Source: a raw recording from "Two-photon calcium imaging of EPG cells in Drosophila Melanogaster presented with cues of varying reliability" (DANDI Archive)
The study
The authors image EPG (head-direction, or compass) neurons in head-fixed Drosophila walking on an air-supported ball, to ask how cue reliability shapes the head-direction signal and how cues are combined and learned. EPG axons tile the protocerebral bridge, a row of glomeruli in which each half maps the full circle of directions.

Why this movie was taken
It is one of many recordings under different cue conditions. Here an adult female (fly 37, 60D05/GCaMP7f) has a bright stripe and wind together, both in closed loop (moving with its own turns). GCaMP7f brightens with calcium, a proxy for activity. The bridge runs across the frame. Top: two-photon fluorescence, mean of 12 planes, so depth is lost. Bottom: rise above each pixel's 20th percentile in this clip, smoothed; steady signal is removed and leftover brain movement can appear. Three volumes are averaged per frame, about 0.33 s apart, 0 to 59.49 s; rigid in-plane motion correction; fixed contrast; scale not recorded; view may be rotated or mirrored. Ball heading (sampled every 1.5 s): small changes until 9 s, back-and-forth turns to about 18 s, nearly constant from 19.5 to 30 s, then turning again; range +13 to -79 degrees. The excerpt was picked for turning among three random stretches.

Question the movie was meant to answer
Where along the bridge is EPG activity, and does its position or strength change as the fly turns or stays still with both cues present?

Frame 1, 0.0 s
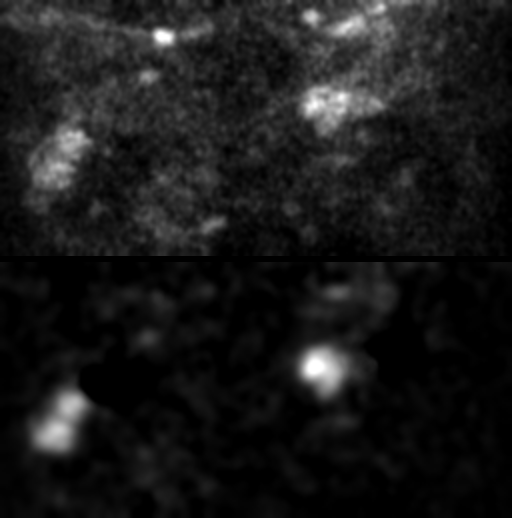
The EPG compass neurons are reporting one heading twice, with one active patch in each half of the protocerebral bridge. From other work, each EPG neuron has dendrites in a wedge of the ellipsoid body and sends an axon to a bridge glomerulus. Mutual excitation with partner cells and broad inhibition (including Delta7 neurons in the bridge) sustain a single bump of activity on the ring, which the axons copy into both halves. Turning signals carried by PEN neurons push the bump around, while ring neurons bring in visual and wind cues that anchor it, through inhibitory synapses adjusted by experience. With stripe and wind moving together in closed loop, the question is how closely and how strongly the bump follows heading.

At this moment GCaMP7f reports high calcium in EPG terminals toward the outer end of one half and nearer the midline in the other, as expected if the paired bumps sit about one bridge-half apart. Both patches stand well above their own baseline, the medial one more strongly, and the glomeruli between them are quiet, probably through inhibition. The bright fibres and spot above the bridge almost vanish once steady signal is removed, so they are not part of the bump. Ball heading is changing little, but one frame cannot show whether the bump is stable.

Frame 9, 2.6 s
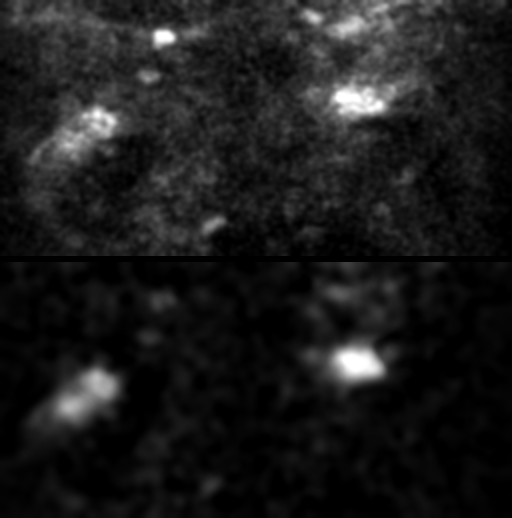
The compass bump has moved along the ring by roughly one glomerulus, and both bridge copies moved together. Activity in one half shifts from its outer end toward the midline, while its partner shifts away from the midline. This shared direction along the bridge is expected when one ring bump is copied into two halves, and brain motion is unlikely because the steady spot above the bridge stays put.

The shift is not smooth. Around 1.3 s both copies briefly lean the opposite way; by 1.6 s activity in the inner half spans neighbouring glomeruli, and by 2.3 s the newly recruited EPG terminals dominate while the earlier ones dim. Probably PEN input excites the next EPG neurons while inhibition silences the previous ones, with calcium decay adding overlap.

Sampled heading changes little here, so the bump may be following a small, fast turn between samples or drifting relative to the cues; these frames cannot decide.

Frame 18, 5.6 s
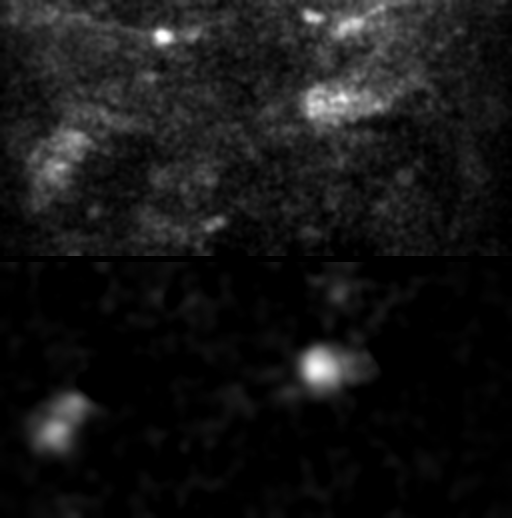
The compass bump has gone back to about where it started, so the earlier move was a brief excursion and not the start of a steady drift. Between 2.6 and 3.6 s, EPG activity shifts toward the midline in the brighter half and toward the outer end in the other, again in the same direction along the bridge. The return then wavers: from 3.9 to 4.6 s neighbouring EPG terminals in the brighter half are almost equally active, and by 5.2-5.6 s the medial ones dominate again, with only a faint shoulder remaining. The other half wavers in step, which argues for a change in the shared ring signal.

One glomerulus covers about 45 degrees, but a bump sitting near the border between two can swap the stronger one after a much smaller movement. Small body turns carried by PEN input, or noise around a cue-anchored position, could therefore both explain this; heading samples 1.5 s apart cannot separate them.

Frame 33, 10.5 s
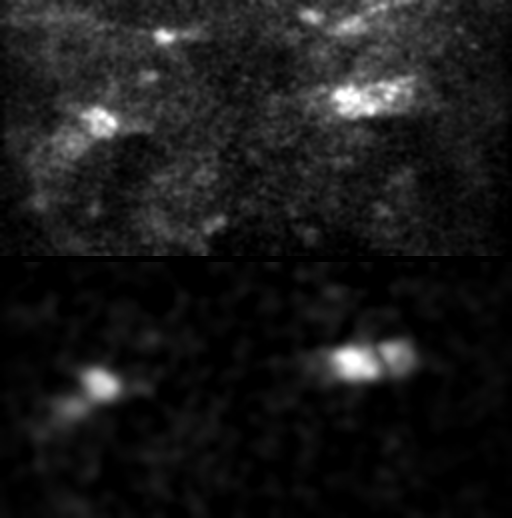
The compass bump holds its place for about four seconds and then moves quickly as the fly starts turning. From 5.6 to 8.8 s, EPG activity stays in the same glomeruli while its peak gradually weakens, fitting the small heading changes. At 9.8 s a faint shoulder appears on the lateral side of the inner copy. By 10.5 s that copy has moved outward across two neighbouring glomeruli, while the other has left the outer end for glomeruli nearer the midline. The shift is a little over one glomerulus within 0.7 s, in the same direction as the first excursion and reaching slightly further. Recorded heading changes by 54 degrees between 9.0 and 10.5 s (-9 to -63), close to what a shift of one to one and a half 45-degree glomeruli should encode, so PEN turning input is probably pushing the bump, with stripe and wind moving in register.

Both copies also brighten, including in raw fluorescence, returning to about their strength during the first excursion. In other recordings, EPG bump amplitude rises with rotational speed, an effect that depends on the ExR2 dopamine neurons (PMC9729112), so turning drive may explain this and quiet behaviour the earlier fading.

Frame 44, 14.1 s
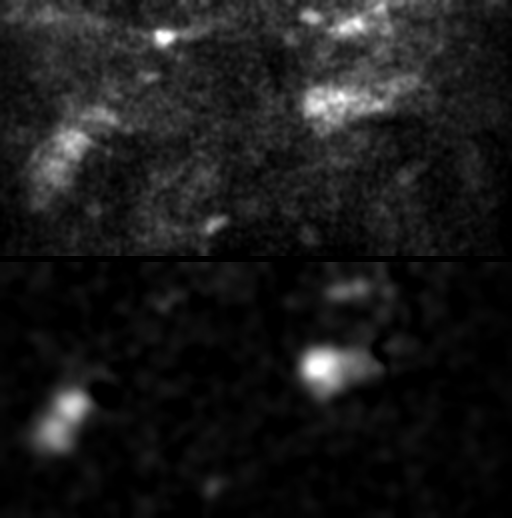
The compass bump is swinging to and fro along the ring, in step with the back-and-forth turns recorded over this stretch. From 10.5 to 12.1 s both copies retreat: EPG activity moves toward the midline in the inner, brighter copy and outward in its partner, as recorded heading goes from -63 to -30 degrees by 12.0 s. By 12.7-13.4 s they have swung forward again, and by 14.1 s they have crossed back by about one and a third glomeruli to near the starting position. That last step takes at most 0.7 s. Heading at 13.5 s is already -23 degrees, so the fly had probably begun the matching turn just as the bump left its forward position. PEN neurons of the two sides probably push the bump alternately as the fly reverses its turns, though the turn behind the forward swing at 12.7-13.4 s falls between samples.

The EPG terminals just left behind lose most of their added signal within 0.7 s in both halves but stay above the lowest levels they reach in quieter moments, so the bump moving away plus reporter decay accounts for the dimming; active suppression is possible but not shown. The inner copy's peak is lower at 12.7-13.4 s mainly because two glomeruli share the activity, so this is not clear evidence of a weaker bump.

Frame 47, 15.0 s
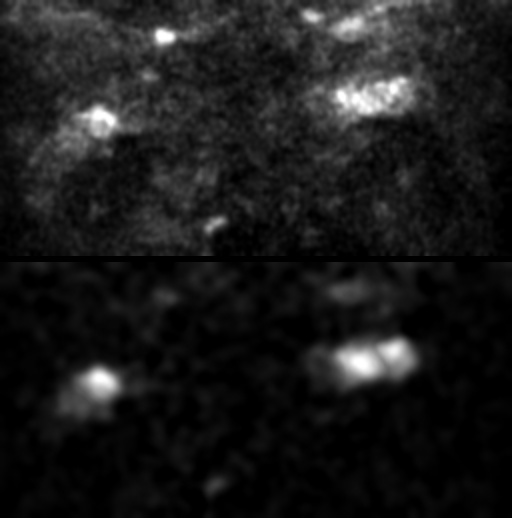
The compass bump swings forward again, and this time the frames resolve it travelling through neighbouring EPG neurons. In the inner copy, the medial terminals dominate at 14.1 s, share activity with the next glomerulus at 14.4 s, then fade as that neighbour leads at 14.7 s; by 15.0 s activity spans the middle and more lateral glomeruli. The other copy passes activity in step from its two outer glomeruli toward the midline. Because intermediate glomeruli peak in turn, a sliding bump fits better than a jump, as expected if PEN input keeps exciting the next EPG neurons during a turn, although GCaMP7f decay blurs the handover.

The shift is about one and a third glomeruli, or roughly 60 degrees, in 0.9 s, plausible for a fast turn, and it ends with recorded heading back at -64 degrees, close to its value at the 10.5 s forward position. The same EPG neurons are active at both times, so within this stretch a given heading returns the bump to the same place on the ring. The lateral terminals that were nearly quiet at 14.1 s are now among the most active, simply because the bump has come back to them. Overall bump strength shows no clear change.

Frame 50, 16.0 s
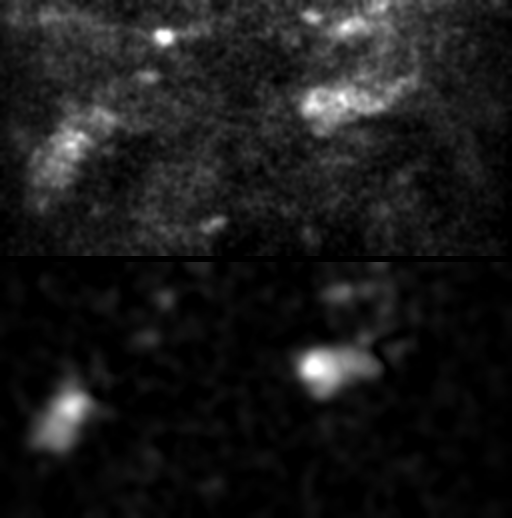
The compass bump pauses at the forward end of its swing, then reverses and runs back through the same EPG neurons in the opposite order. From 15.0 to 15.4 s it barely moves. By 15.7 s the middle glomerulus leads in the inner copy, and by 16.0 s the medial terminals do. The other copy keeps pace: activity is shared by two glomeruli at 15.7 s and has moved toward the outer end by 16.0 s, where it is broader and somewhat dimmer.

The return covers about one and a third glomeruli in about 0.6 s, probably as the fly reverses its turn and the opposite PEN population drives the bump; recorded heading is -64 degrees at 15.0 s and +13 degrees at the next sample, a turn in the matching direction. The lateral terminals in the inner copy lose about half of their added signal in each 0.3 s frame and are still slightly raised at 16.0 s. That smooth fall is what a bump moving away, blurred by GCaMP7f decay, would give, so no extra inhibition needs to be invoked. Ending near the 14.1 s position fits a heading map that stays anchored through reversals.

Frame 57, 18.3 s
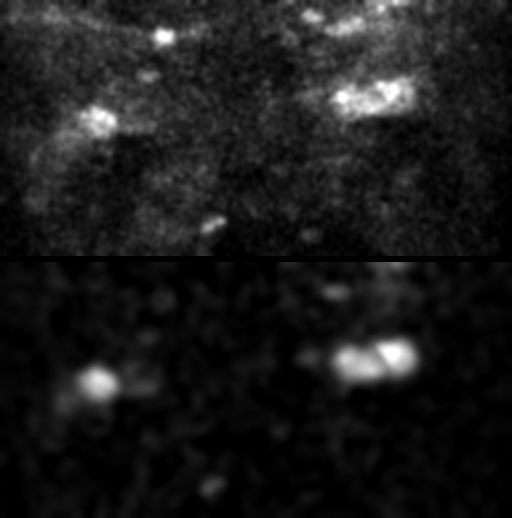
The compass bump finishes its return, holds for about 0.7 s, then swings forward again through the same EPG neurons. From 16.3 to 17.0 s activity is confined to the medial terminals in the inner copy and stays near the outer end in the other. By 17.7 s the next glomerulus shares the signal; by 18.0 s the middle and lateral ones carry it, and by 18.3 s the lateral one leads slightly while the medial terminals fall near baseline. The other copy moves toward the midline in step. The shift is roughly one and a half to two glomeruli in 1.3 s, probably PEN-driven during the last of the recorded back-and-forth turns.

The two copies differ in width: during the hold the inner copy fills one glomerulus while its partner spans two, and at 18.3 s this is reversed. In other work, EPG neurons projecting to opposite halves interleave around the ring, offset by about 22.5 degrees, so a bump centred on one glomerulus in one half should straddle two in the other.

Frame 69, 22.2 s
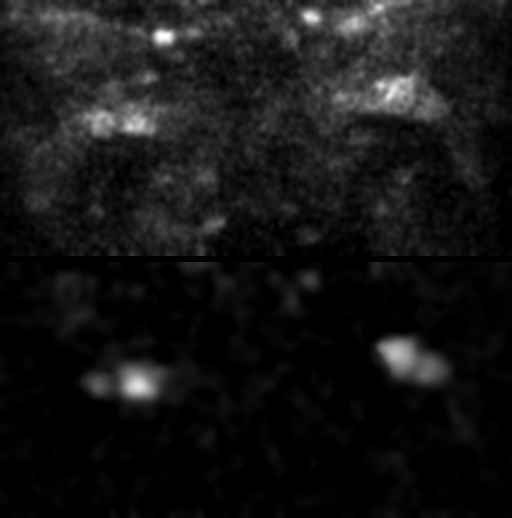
The compass bump keeps creeping forward after the fast swings end, while recorded heading becomes nearly constant. From 18.3 to 19.6 s, the middle terminals of the inner copy fade and leave the lateral glomerulus dominant. By 20.9-22.2 s, EPG terminals one glomerulus further out join in, beyond the range of the earlier swings described. The other copy hands activity toward the midline, sharing it between two glomeruli before the more medial one leads by 21.6 s.

The whole shift is about one glomerulus in four seconds, several times slower than the earlier swings. Its first part may finish a turn, but the continued shift after 19.5 s suggests drift relative to heading, perhaps from slightly unbalanced PEN input or imperfect cue anchoring. A small movement across a glomerular border remains possible; calcium decay alone cannot recruit new terminals.

The inner copy also dims, including in raw fluorescence, consistent with weaker movement drive. The alternating widths of the copies again support the half-glomerulus offset.

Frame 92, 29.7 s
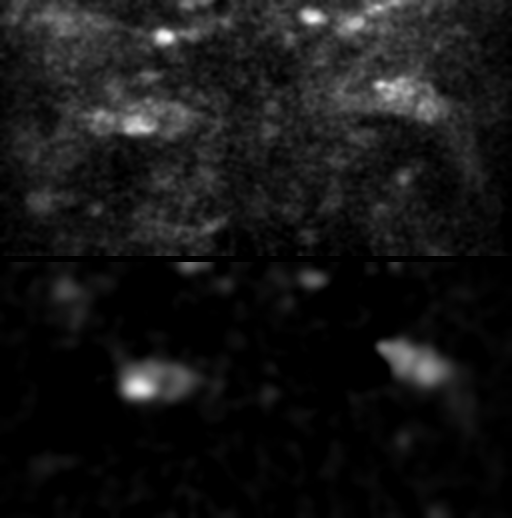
The compass bump keeps wandering slowly, and its copies keep weakening, while recorded heading stays fixed at -79 to -78 degrees. The creep continues after 22.2 s: by about 24 s, EPG terminals further out brighten in the inner copy until they match or pass their neighbour, and in the other half the glomerulus nearest the midline takes over and a faint shoulder appears still closer to the midline. This adds about a third of a glomerulus. By 25.5-28.4 s the bump has eased part of the way back, and a similar small forward nudge returns at 29.1-29.7 s. Since 19.5 s it has moved roughly half a glomerulus or more with almost no recorded turn, so it is no longer where the earlier turning would place this heading. New terminals are recruited as others fade, so this is a real shift in the population and not only dimming.

Drift in a ring whose anchoring is weak while the fly is still, from slightly unbalanced PEN input or noise, is a likely cause; the stationary stripe and wind do not hold the bump exactly. Summed raw signal above floor is about a third lower than during the earlier swings, probably because movement-related drive is low, although a small spot above the bridge changes too, so slight focus movement may contribute.

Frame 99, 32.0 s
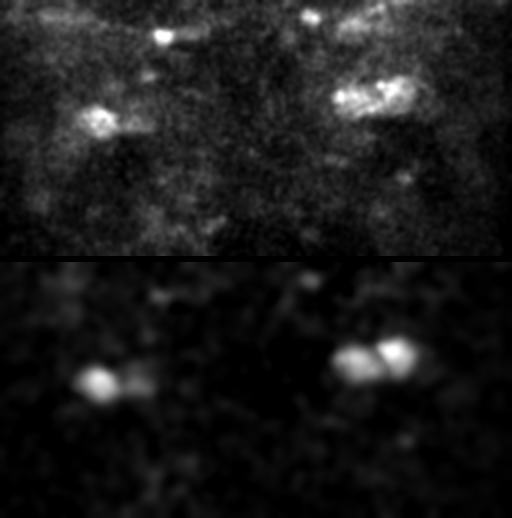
The compass bump leaves its far position and starts back before the recorded heading has changed much. Between 29.7 and 30.4 s the small forward nudge fades. By 30.7 s the middle terminals lead in the inner copy, and EPG terminals nearer the outer end join in the other. At 31.4 s more medial terminals light up in the inner copy; the advance then wavers at 31.7 s before they strengthen by 32.0 s, with the outer glomerulus dominant in the other half.

The shift is just under one glomerulus, mostly after 30.4 s, slower than the fastest swings. By 31.4 s more than half of it is done, about 25-30 degrees, although recorded heading has gone only from -78 to -75 degrees. The bump is therefore mostly undoing the offset built up during stillness, as if cue input through ring neurons, or renewed self-motion input through PEN neurons, pulled it back into register; a quick turn and return between heading samples is the alternative. The inner copy also brightens clearly, including in raw fluorescence, starting at 30.7 s. Bump strength follows rotational speed in other work (PMC9729112), so this probably marks the fly beginning to move again.

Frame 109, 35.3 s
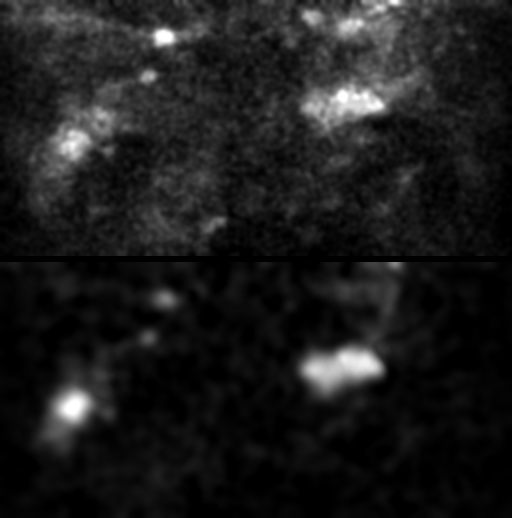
The compass bump keeps moving toward its starting place without quite reaching it, advancing in steps with partial reversals. At 32.7-33.0 s it wavers as the two active glomeruli of the inner copy trade the lead. By 33.7 s the more medial EPG terminals carry nearly all of that copy's activity, while the other copy recruits a glomerulus nearer the outer end. It slips partly back by 34.6 s, then moves almost one glomerulus by 35.3 s, lighting up terminals still closer to the midline in one half and further out in the other. It stops roughly half a glomerulus short of its position at 0 s.

The net shift is about one glomerulus, or 45 degrees. Recorded heading is -60 degrees at 33.0 s and -54 at 34.5 s, and the bump sits in nearly the same place at those two times, so it is back in register with heading. Brief turns that let PEN input from the two sides compete probably explain the hesitations between samples.

The copies alternate in width as they advance, again fitting the half-glomerulus offset, so the sharper inner peak at 33.7 s need not mean a stronger bump. Fibres above the bridge also change, so slight brain movement may affect brightness, but it does not explain the coordinated handover.

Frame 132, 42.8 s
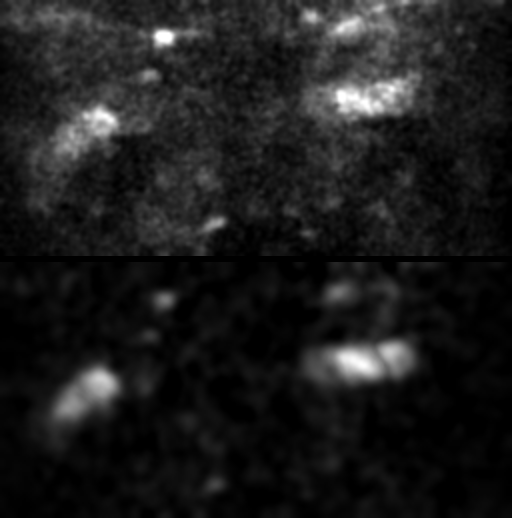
The compass bump rocks to and fro several times within about one glomerulus, as the fly makes small reversing turns. By 36.6 s it has moved forward: EPG activity leaves the more medial terminals of the inner copy for more lateral ones, while the other copy shifts toward the midline. By 37.9 s both have returned and hold until 38.9 s. The bump nudges forward at 39.6 s, back at 40.2 s, forward again at 40.9-41.5 s, and back at 42.2-42.5 s, when the medial terminals of the inner copy lead. By 42.8 s it is moving forward once more.

The middle glomerulus of the inner copy stays active through nearly all of this while its two neighbours trade places. Sampled headings agree: -63 degrees at 36.0 s, -35 to -43 at 37.5-40.5 s when the bump is nearer its starting side, and -9 at 42.0 s as it reaches the back of its range. Alternating turns pushed by opposing PEN populations therefore explain the rocking better than noise about a fixed position.

At 42.8 s, EPG activity spans three glomeruli in the inner copy. The bump is sweeping forward at that moment, so movement during averaging and GCaMP7f decay broaden it; this need not mean a less certain heading signal. The bump stays strong, consistent with continued turning drive.

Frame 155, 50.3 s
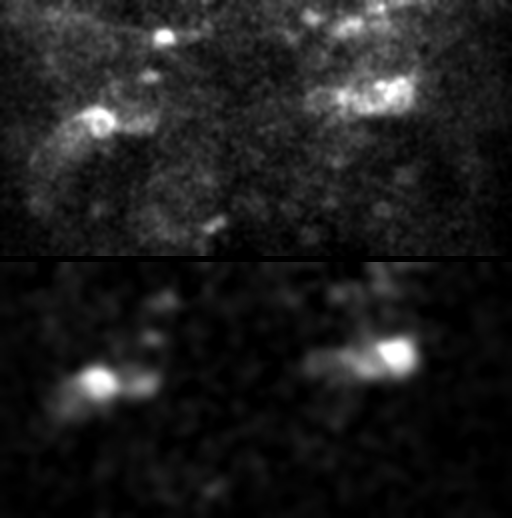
The compass bump makes a series of fast, wide swings, each carried by both copies. It completes the forward move by 43.1-43.5 s, when the lateral EPG terminals of the inner copy carry nearly all of its activity. It is back on the middle glomerulus by 44.5 s and holds to 45.4 s. By 46.4 s the medial terminals lead; by 47.4-47.7 s activity is again almost entirely in the lateral glomerulus, a forward shift of about one and a half glomeruli in roughly one second. The bump slips back by 49.0 s, reaches the medial terminals at 49.7 s, and is forward again by 50.3 s. The other copy moves the same way each time.

Recorded heading follows these reversals: -71 degrees at 43.5 s, -46 at 45.0 s, -19 at 46.5 s, -68 at 48.0 s and -18 at 49.5 s. The bump is therefore tracking real turns across the ring, probably pushed by PEN neurons of the two sides in alternation. At 50.3 s the inner copy trails a faint tail across its middle and medial terminals. The bump was on those terminals only 0.6 s before and crossed three glomeruli within one averaged frame, so the tail is probably residual calcium and motion blur, and need not mean a broader heading estimate. Signal remains strong throughout.

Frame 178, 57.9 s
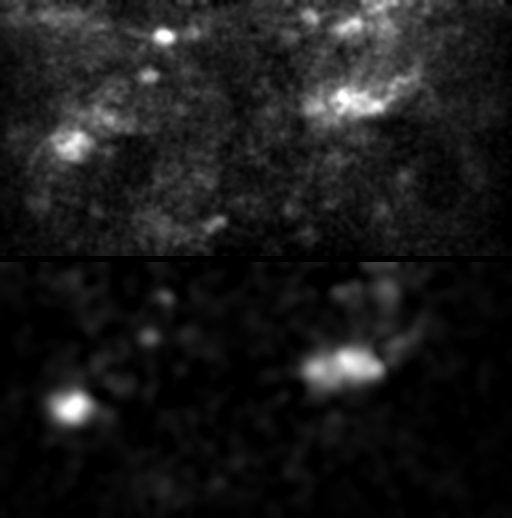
The compass bump keeps swinging quickly to and fro, with no steady period. It stays on the lateral glomerulus of the inner copy to 51.3 s, moves back toward the midline of that half by 52.3 s, forward by 53.0 s, back by 53.6 s, forward at 54.3-54.9 s, back at 55.6-55.9 s and forward again by 56.5 s. Each leg covers roughly three quarters to one glomerulus in 0.7-1.3 s. By 57.9 s both copies have reversed by nearly one and a half glomeruli. The middle and lateral EPG terminals of the inner copy trade the lead while the other half passes activity between its matching glomeruli, always in the same direction.

Recorded headings of -77, -53, -65, -37 and -69 degrees at 51.0, 52.5, 54.0, 55.5 and 57.0 s agree with bump position to within a few degrees, so the fly is turning back and forth about once every two seconds and the compass follows it. Alternating PEN input from the two sides is the probable drive. The bump stays bright throughout this sustained turning, unlike in the quiet stretch from 22 to 29 s, which supports a link between turning drive and EPG activity. The copies swap widths repeatedly as they move, again fitting the half-glomerulus offset.

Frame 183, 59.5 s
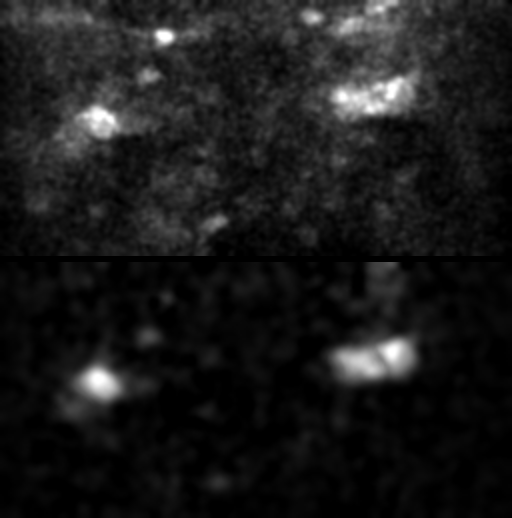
The compass bump reverses again and slides forward by about one glomerulus, roughly 45 degrees, then changes little to the end. In the inner copy, the medial EPG terminals fade until the middle glomerulus carries almost everything at 58.5 s, and by 58.8 s the lateral glomerulus has joined it. The other copy passes activity from its outer glomerulus, through a shared stage at 58.5 s, to the next one toward the midline. PEN input from a renewed turn is the probable driver.

The half-glomerulus offset is especially clear here: the copies swap widths twice within one continuous move. The bright inner peak at 58.5 s therefore reflects concentrated activity more than a stronger bump.

Over the minute, both copies stayed paired and moved in step. Outside the long still stretch (19.5-31.5 s), bump position tracks the sampled heading closely (correlation magnitude 0.98, best with the calcium signal about 0.2-0.3 s behind heading). During that stretch it wandered some 25-40 degrees away from where the same mapping would place it and weakened, then came back into register as movement resumed. The 1.5 s heading samples still hide many individual turns.

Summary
EPG compass neurons hold one bump of activity on the ellipsoid body ring, and their axons copy it into both halves of the bridge. In other work, recurrent excitation and broad inhibition sustain the bump, PEN neurons push it during turns (PMC5440168), and ring neurons anchor it to visual and wind cues. Here the copies stayed paired and moved in step. The bump started toward the outer end of one half and near the midline of the other, made a brief excursion (about 2-3.5 s), wavered, then held and weakened to 9.8 s. From about 10 to 18 s it swung to and fro by up to about one and a half glomeruli, passing through neighbouring terminals. With heading nearly constant it crept to its farthest position by about 24 s and lingered there, weaker, to 30.4 s. It returned most of the way by 35.3 s, rocked over about one glomerulus to 42.5 s, then made fast, repeated swings to the end.

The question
Yes for position, largely for strength. EPG activity forms one patch per bridge half, and both patches move the same way along the bridge. Outside the long still stretch, bump position matches the sampled heading closely (correlation magnitude 0.98; scatter about 6 degrees), with calcium about 0.2-0.3 s behind, and one glomerulus corresponds to nearly 45 degrees of turning. While heading was constant (19.5-30 s) the bump did not hold exactly: it wandered some 25-40 degrees beyond the position that mapping predicts. Strength also follows turning: summed signal above floor was about half its turning level in the quiet period before 10 s and about two thirds of it at 22-29 s, and it stayed high through the constant swings after 33 s. In other flies bump amplitude rises with rotational speed, an effect that needs ExR2 dopamine neurons (PMC9729112). Heading samples 1.5 s apart leave many swings unpaired, and this clip cannot separate stripe from wind.

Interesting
1. The copies alternate in width: when one fills a single glomerulus, its partner often spans two. The positions at which the lead passes from one glomerulus to the next alternate between the halves, about half a glomerulus apart, as expected from the 22.5-degree offset of EPG wedges projecting to opposite halves (PMC9477501). This would let the pair sample heading more finely. Confident. Test: compare how well heading can be decoded from one half and from both.

2. The bump drifted while the fly was still, then mostly realigned (30.4-31.7 s) before recorded heading had changed by more than a few degrees. Weak anchoring at rest, with cue or self-motion input restoring it when movement resumes, would explain this; an unsampled small turn is the alternative. A recording of the same fly with the stripe alone shows a similar shift with dimming while heading was constant, so this is not special to two cues. Moderate confidence. Test: align full-rate heading with bump position, and compare drift and realignment with one cue, both or none.

3. The bump was dimmer in quiet periods than during turning even when it occupied the same glomeruli (about 8 s versus 16.5 s, and 20 s versus 56.5 s), so reporter level is not the cause. Turning or arousal drive, perhaps dopaminergic, is likely; forward walking was not available, and slight focus change may contribute. Moderate confidence. Test: regress amplitude on turning and forward speed, with and without ExR2 activity.

